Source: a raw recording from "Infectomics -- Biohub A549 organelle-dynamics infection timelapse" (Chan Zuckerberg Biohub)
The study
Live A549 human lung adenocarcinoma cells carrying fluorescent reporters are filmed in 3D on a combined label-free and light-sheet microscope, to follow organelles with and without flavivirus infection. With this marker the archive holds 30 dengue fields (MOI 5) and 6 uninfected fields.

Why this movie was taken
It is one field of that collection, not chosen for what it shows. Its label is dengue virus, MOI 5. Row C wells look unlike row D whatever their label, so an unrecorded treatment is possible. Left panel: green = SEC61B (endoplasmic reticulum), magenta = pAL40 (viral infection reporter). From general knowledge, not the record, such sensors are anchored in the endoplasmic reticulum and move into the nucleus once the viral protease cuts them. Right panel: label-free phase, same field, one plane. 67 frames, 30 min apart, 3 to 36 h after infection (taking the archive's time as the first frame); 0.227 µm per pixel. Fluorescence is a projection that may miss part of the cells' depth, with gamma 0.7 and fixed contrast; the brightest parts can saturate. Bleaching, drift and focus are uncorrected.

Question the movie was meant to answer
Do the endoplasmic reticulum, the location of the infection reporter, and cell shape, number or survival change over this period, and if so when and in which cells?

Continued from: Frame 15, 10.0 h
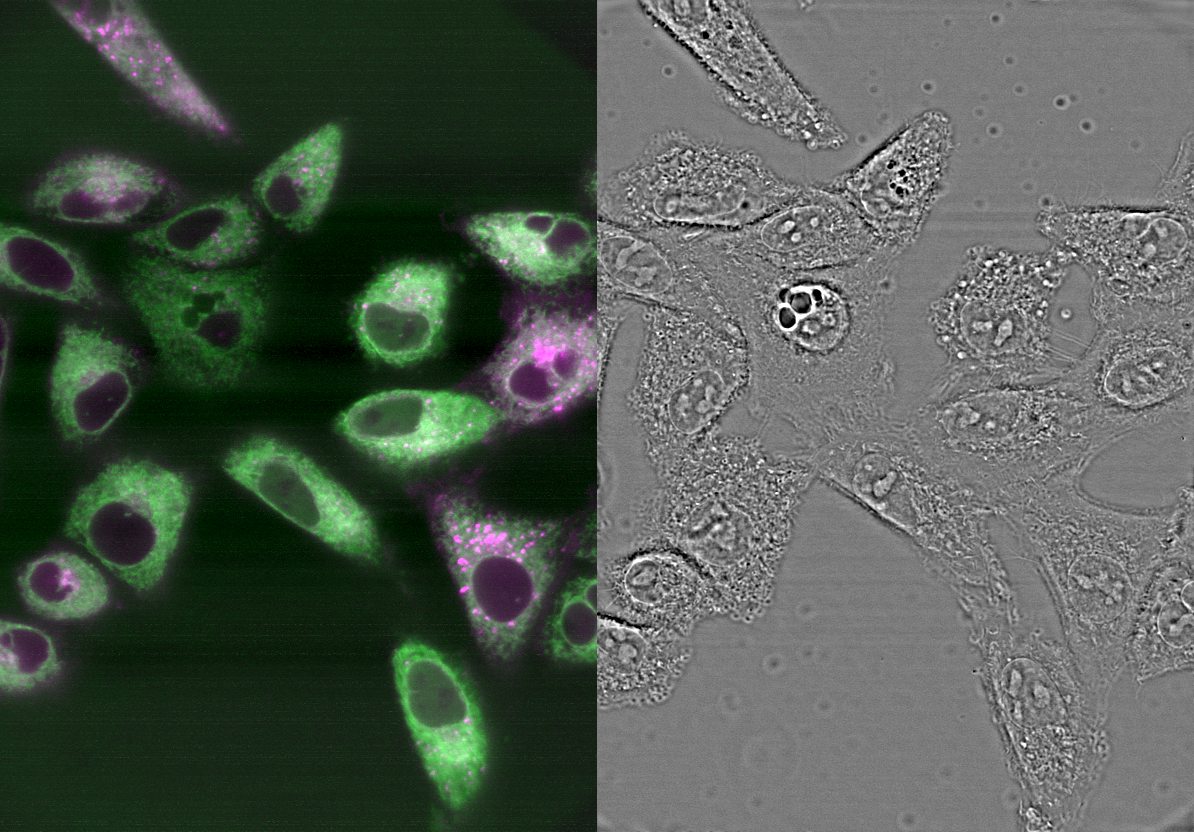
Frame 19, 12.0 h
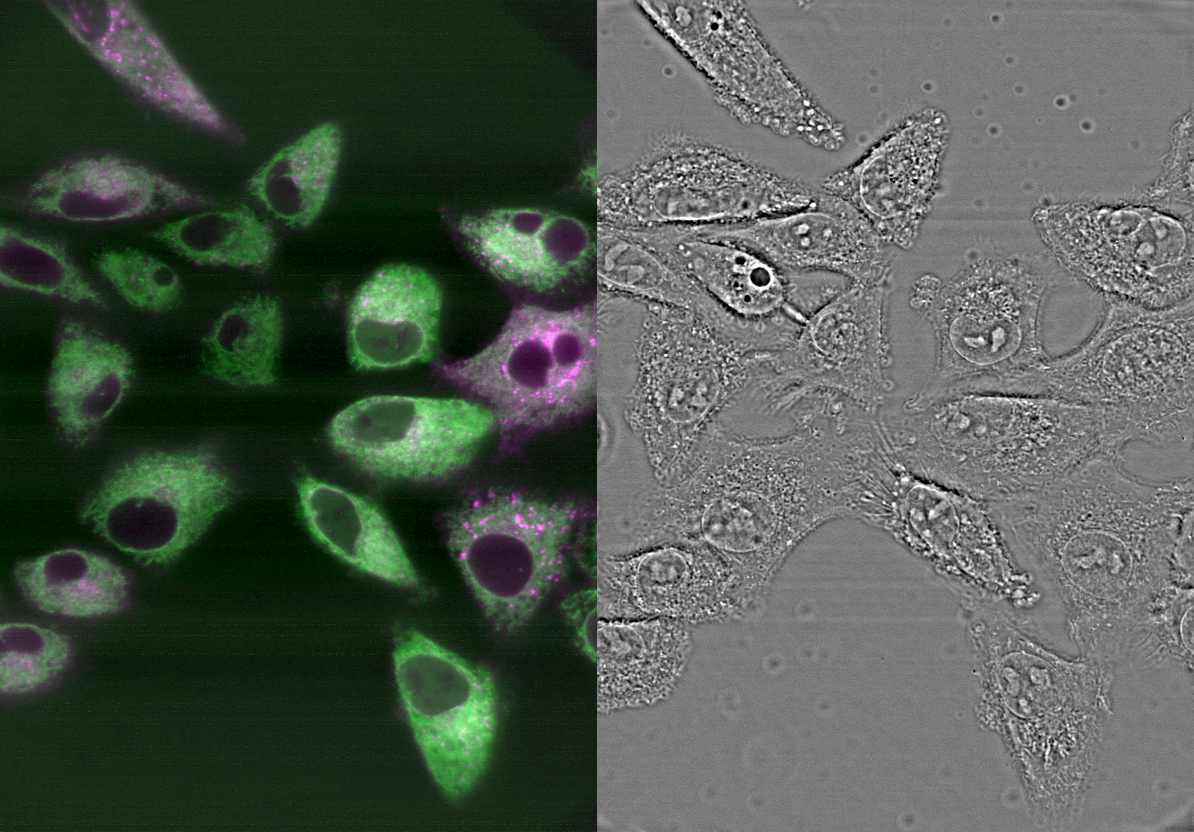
The flat, vacuole-bearing cell divides, so neither dengue exposure nor its large inclusions prevented mitosis. It is still spread at 10.5 h. By 11.0 h it has rounded, leaving retraction fibres, and by 11.5 h it is constricted into two strongly blebbing halves. The blebs could suggest apoptosis, but by 12 h there are two respreading cells joined by a thin strand, probably a midbody bridge awaiting abscission. The vacuoles went almost entirely to the upper-left daughter, where SEC61B skirts a round void matching a phase-dark vacuole rather than a nucleus. Its sister has rebuilt an indented, SEC61B-rimmed nucleus, so this cargo was inherited unequally.

The tapered cell loses its prominent vacuoles, again favouring short-lived fluid compartments. The central cell puts out and largely withdraws a bleb-like protrusion, while the oblique cell below contracts, leaving retraction fibres. In the right pAL40 cell the reporter cluster loosens between two still-dark nuclear lobes. No nucleus gains pAL40, and no cell has died.

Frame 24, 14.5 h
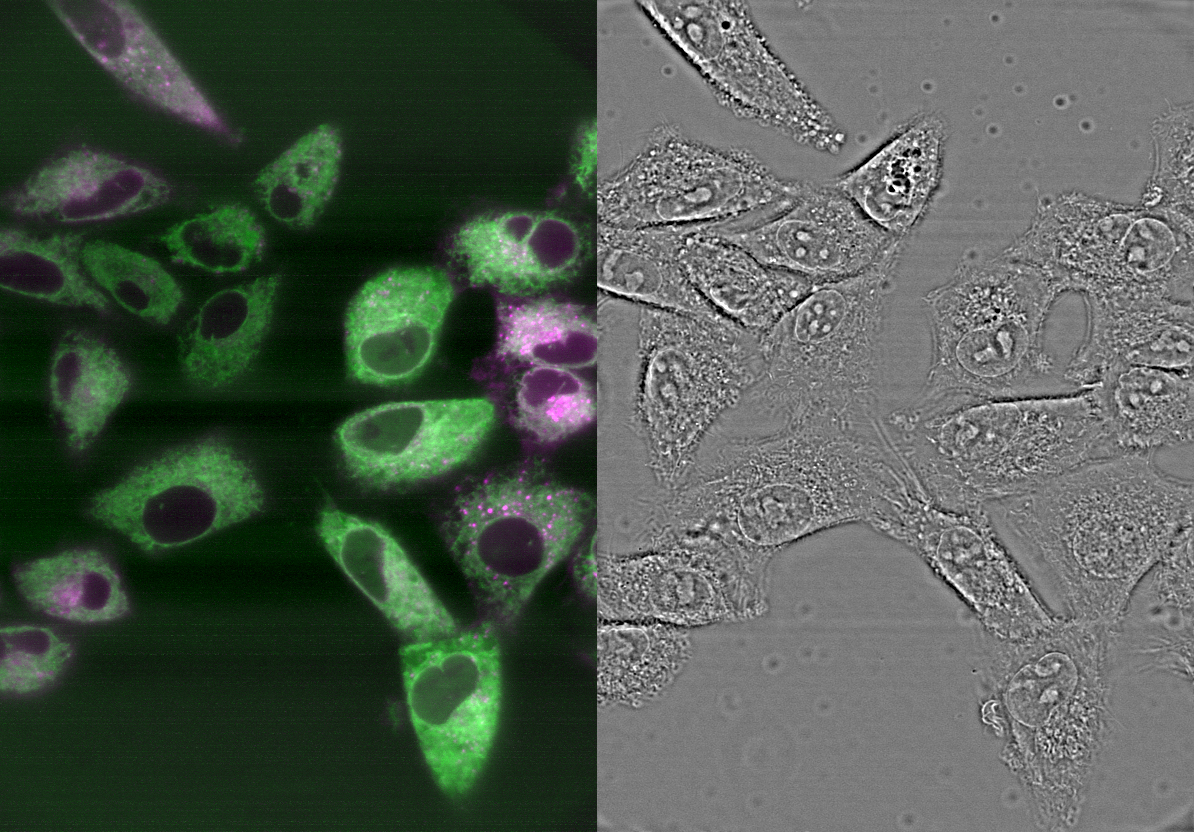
The pAL40-rich right cell divides, giving the clearest test so far of whether free reporter exists. Still spread at 12.0 h, it is a rounded sphere by 12.5 h, with SEC61B and pAL40 excluded from an irregular centre, probably the chromosomes and spindle. Two small daughters are present by 13.0 h and respread afterwards. Both inherit pAL40 puncta, most tightly gathered beside the lower daughter's indented nucleus. Their re-formed nuclei remain darker than the cytoplasm, so mitosis left no obvious nuclear pool of cleaved reporter. The earlier notching and clustering may therefore have been pre-mitotic and centrosomal.

The vacuole-laden daughter shrinks its large void by 12.5 h and loses it by 13.0 h, again favouring fluid compartments. Its bridge shortens to a stub at 13.0-13.5 h, perhaps a midbody remnant, so abscission is probably under way or complete. Conversely, the tapered cell refills with phase-dark vacuoles that displace SEC61B and crowd its nucleus, persisting as several smaller ones.

The oblique cell elongates to meet its lower neighbour, whose nucleus becomes notched. No cell dies.

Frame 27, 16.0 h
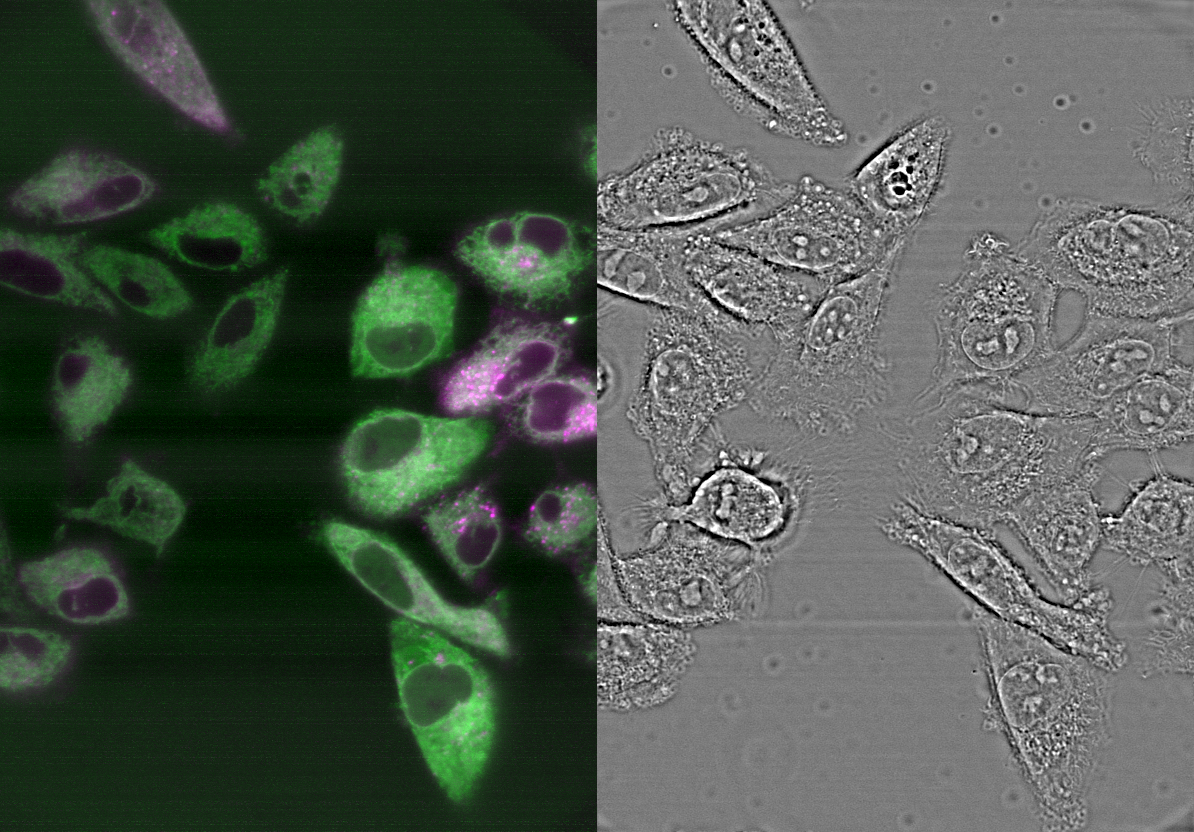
Mitosis continues at 15-16 h, again without freeing visible reporter. The flat cell rich in pAL40 puncta, below the previously divided pair, rounds by 15.0 h with its puncta ringing a cleared centre, probably the chromosomes and spindle. By 15.5 h it is two daughters, both carrying puncta, and by 16.0 h they are respreading. Their SEC61B-rimmed nuclei stay darker than the cytoplasm, so this second pAL40-rich division also gives no sign of protease cleavage.

The large flat cell on the left rounds by 15.5 h. At 16.0 h it is still contracted, with retraction fibres, marginal blebs and an irregular ER around a narrow cleared zone. This probably marks mitosis, but death is not excluded until daughters appear.

The upper-right cell keeps a nucleus divided by SEC61B into one large and one small compartment, as it has since entering view at about 5 h. Between 15.0 and 16.0 h pAL40 gathers in the cleft between them, perhaps at the centrosome. The persistence suggests a stable deep lobe or two nuclei rather than a passing fold. The tapered cell keeps its vacuoles, while the oblique cell blebs at its lower end and recovers within 30 minutes.

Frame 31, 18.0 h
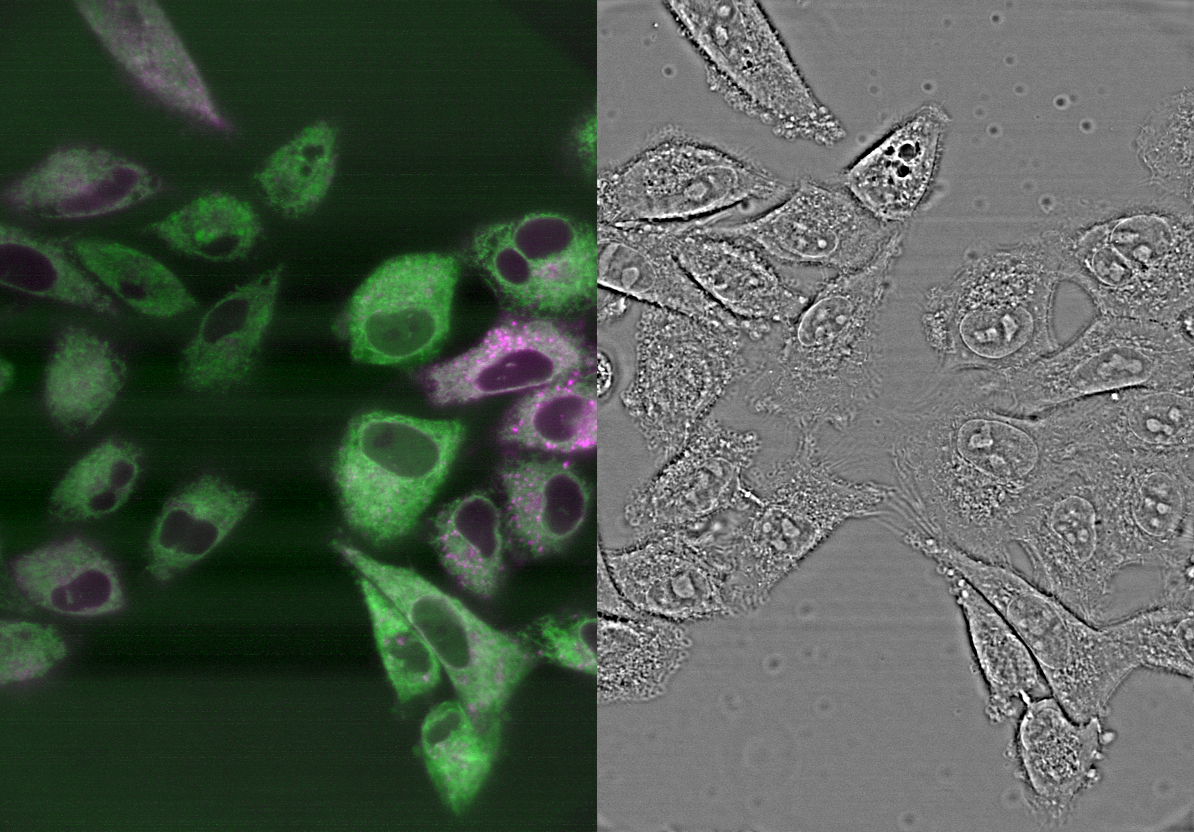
Two more divisions finish, so cells still complete mitosis at 18 h. The contracted left cell is two daughters by 16.5 h, which settles its rounding as mitosis; they then flatten, and one reaches toward the oblique cell. The elongated lowest cell, rich in SEC61B, is still spread at 17.0 h, rounds by 17.5 h around an irregular cleared centre, probably its chromosomes and spindle, and is two daughters by 18.0 h. One is squeezed against the oblique cell, and the other still blebs.

In the earlier pAL40-rich pair, the dense reporter masses loosen into a spread ER pattern with scattered puncta as the cells flatten, while their nuclei stay dark. This is redistribution within the cytoplasm, not protease-driven entry. A mid-left cell's nucleus becomes veiled, but by SEC61B as well as pAL40, so overlapping ER is likelier.

The upper-right cell still holds two unequal SEC61B-rimmed compartments, which rotate around each other without merging; they may be separate nuclei, though a thin connection could be hidden. No death is clear among the fully visible cells.

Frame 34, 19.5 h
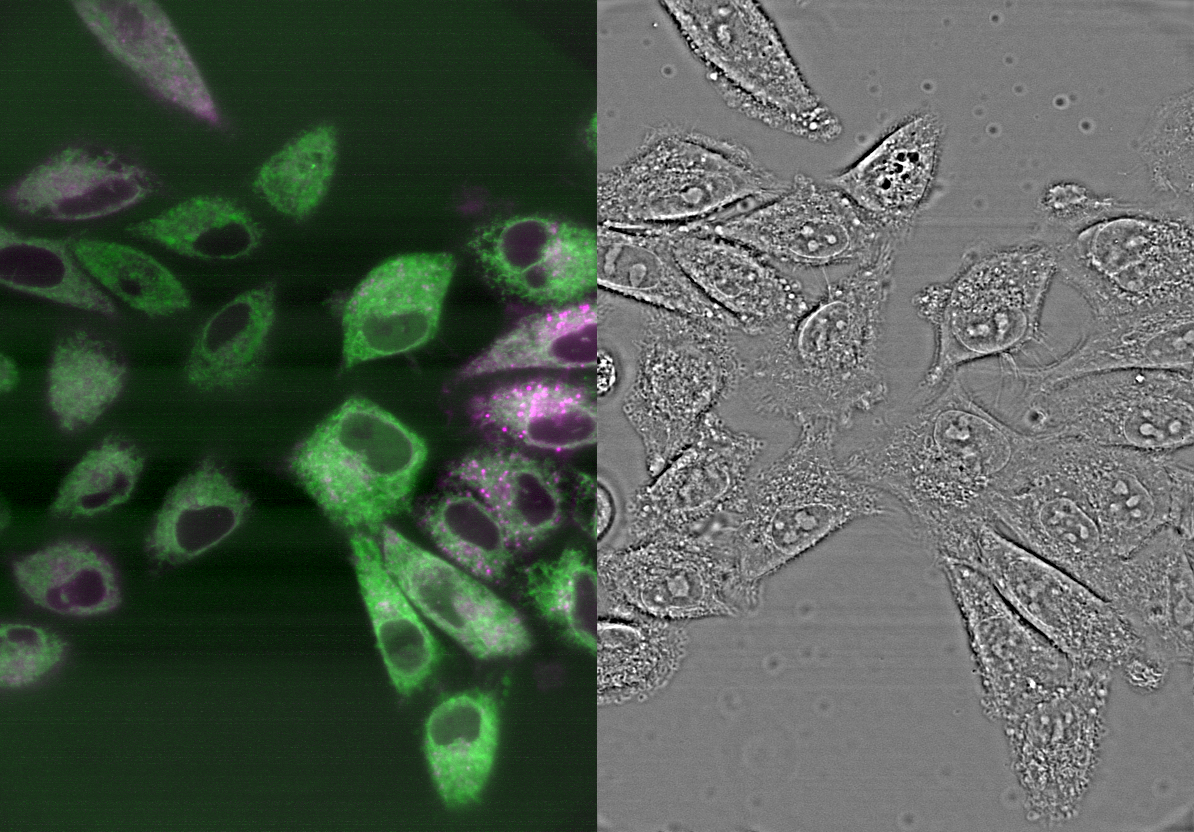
No new division is evident among the fully visible cells between 18 and 19.5 h; those that recently divided are rebuilding interphase shape. The lower pair's bottom daughter stops blebbing and flattens by 18.5 h. Its sister's irregular nucleus is a smooth oval by 19.0 h. One left daughter's two-lobed nucleus similarly becomes a single oval, so these lobes are probably transient clefts left by envelope reassembly. The upper-right cell still shows two compartments, now partly hidden by ER.

In the lower pAL40-rich right cell, reporter covers the nucleus at 18.5 h, but by 19.5 h lies mostly beside a dark nucleus. This looks like overlying ER and puncta moving aside rather than protease-driven entry.

Cell contacts also change: by 19.5 h the oblique cell has shortened and withdrawn from its right neighbour, while the upper central cell contracts, leaving retraction fibres. The tapered cell's large vacuoles give way to smaller ones. No death is clear.

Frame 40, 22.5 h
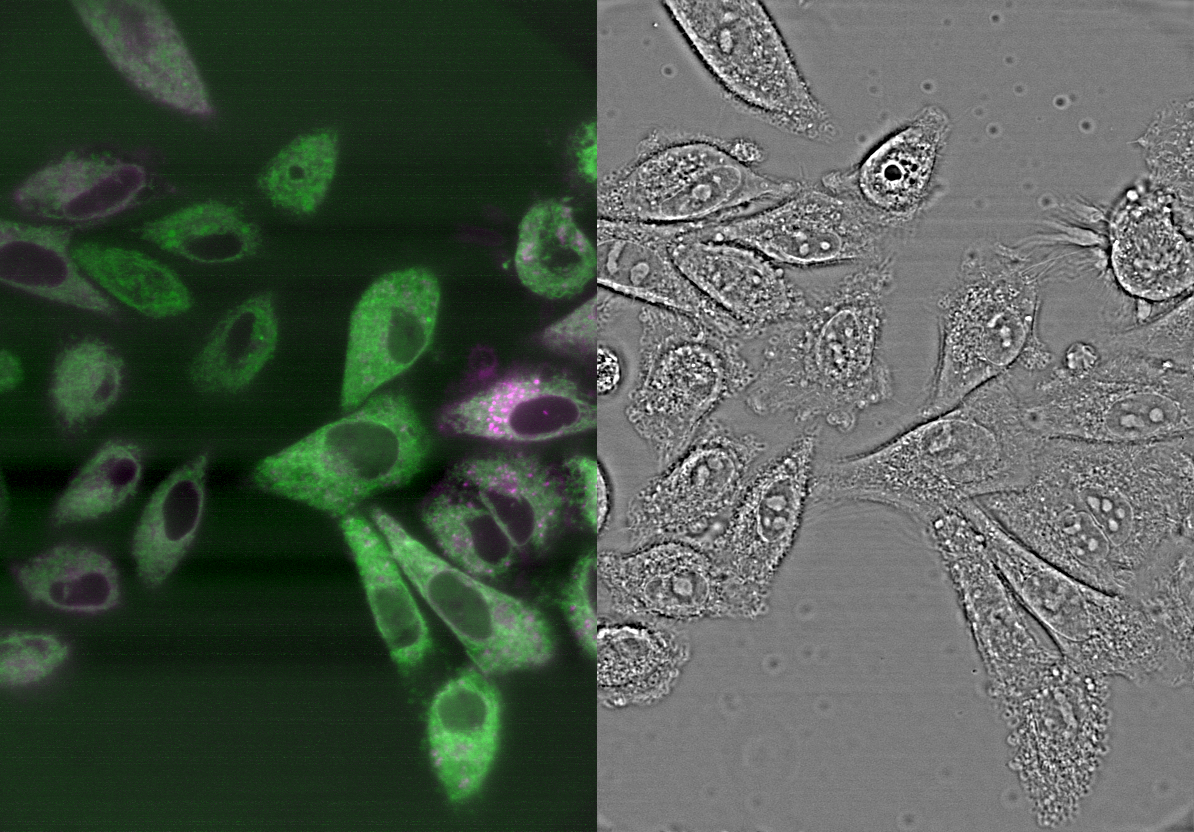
The upper-right cell with two nuclear compartments has probably entered mitosis, suggesting that its unusual nucleus did not prevent entry. It is still attached and interphase-like at 21.0 h, draws in by 21.5 h and is a smooth sphere by 22.0 h. At 22.5 h it remains rounded above retraction fibres, with SEC61B curved around irregular cleared areas, probably chromosomes and spindle. No daughters are visible yet, so arrest or early death is not excluded.

The tapered cell's many vacuoles give way to fewer, larger ones, ending in one prominent SEC61B-free void by 22.5 h. This could reflect fusion or selective swelling, but it has reversed before.

The left cell narrows into a spindle, while the central cell extends leftward and its upper neighbour closes the gap to it. In the lower pAL40-rich cell, puncta stay beside a dark nucleus. The mid-left nucleus partly re-emerges dark, supporting overlying ER as its earlier veil. Protease-driven nuclear entry remains undetected at 22.5 h.

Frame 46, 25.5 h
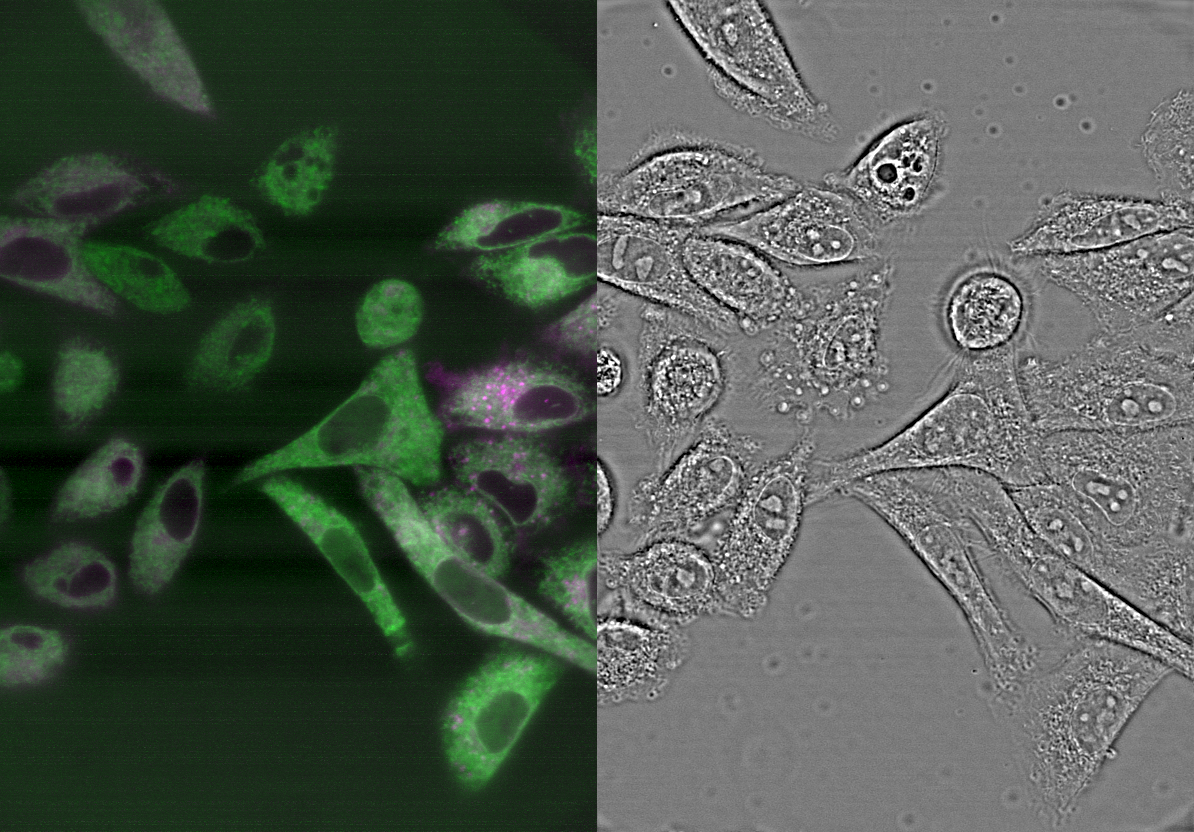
The upper-right cell has completed mitosis: its sphere is replaced by two elongated, spreading daughters by 23.0 h. Its two-compartment nucleus therefore prevented neither entry nor exit. The upper central cell has now probably begun mitosis. It retracts by 24.5 h and is a sphere by 25.0 h, with SEC61B around irregular cleared areas, but no daughters are visible at 25.5 h, so early death is not excluded. SEC61B lines crossed its nucleus and the central cell's at 23.5 h, yet the central cell stayed spread and lost its line, so such folds do not reliably predict division.

The tapered cell's single large void gives way to several, again reversing. The mid-left cell contracts, probably piling ER over its nucleus once more.

The right pair with closely apposed nuclei are the daughters of the punctate pAL40 cell that divided at 15.5 h, pressed so close by 20-22 h that they looked like one binucleate cell; a clearer boundary now separates them. Their lower nucleus shows faint pAL40 at 25.5 h only, and the pAL40-rich cell has a few spots over its otherwise dark nucleus. Overlying puncta could explain both; protease-driven entry remains unproven.

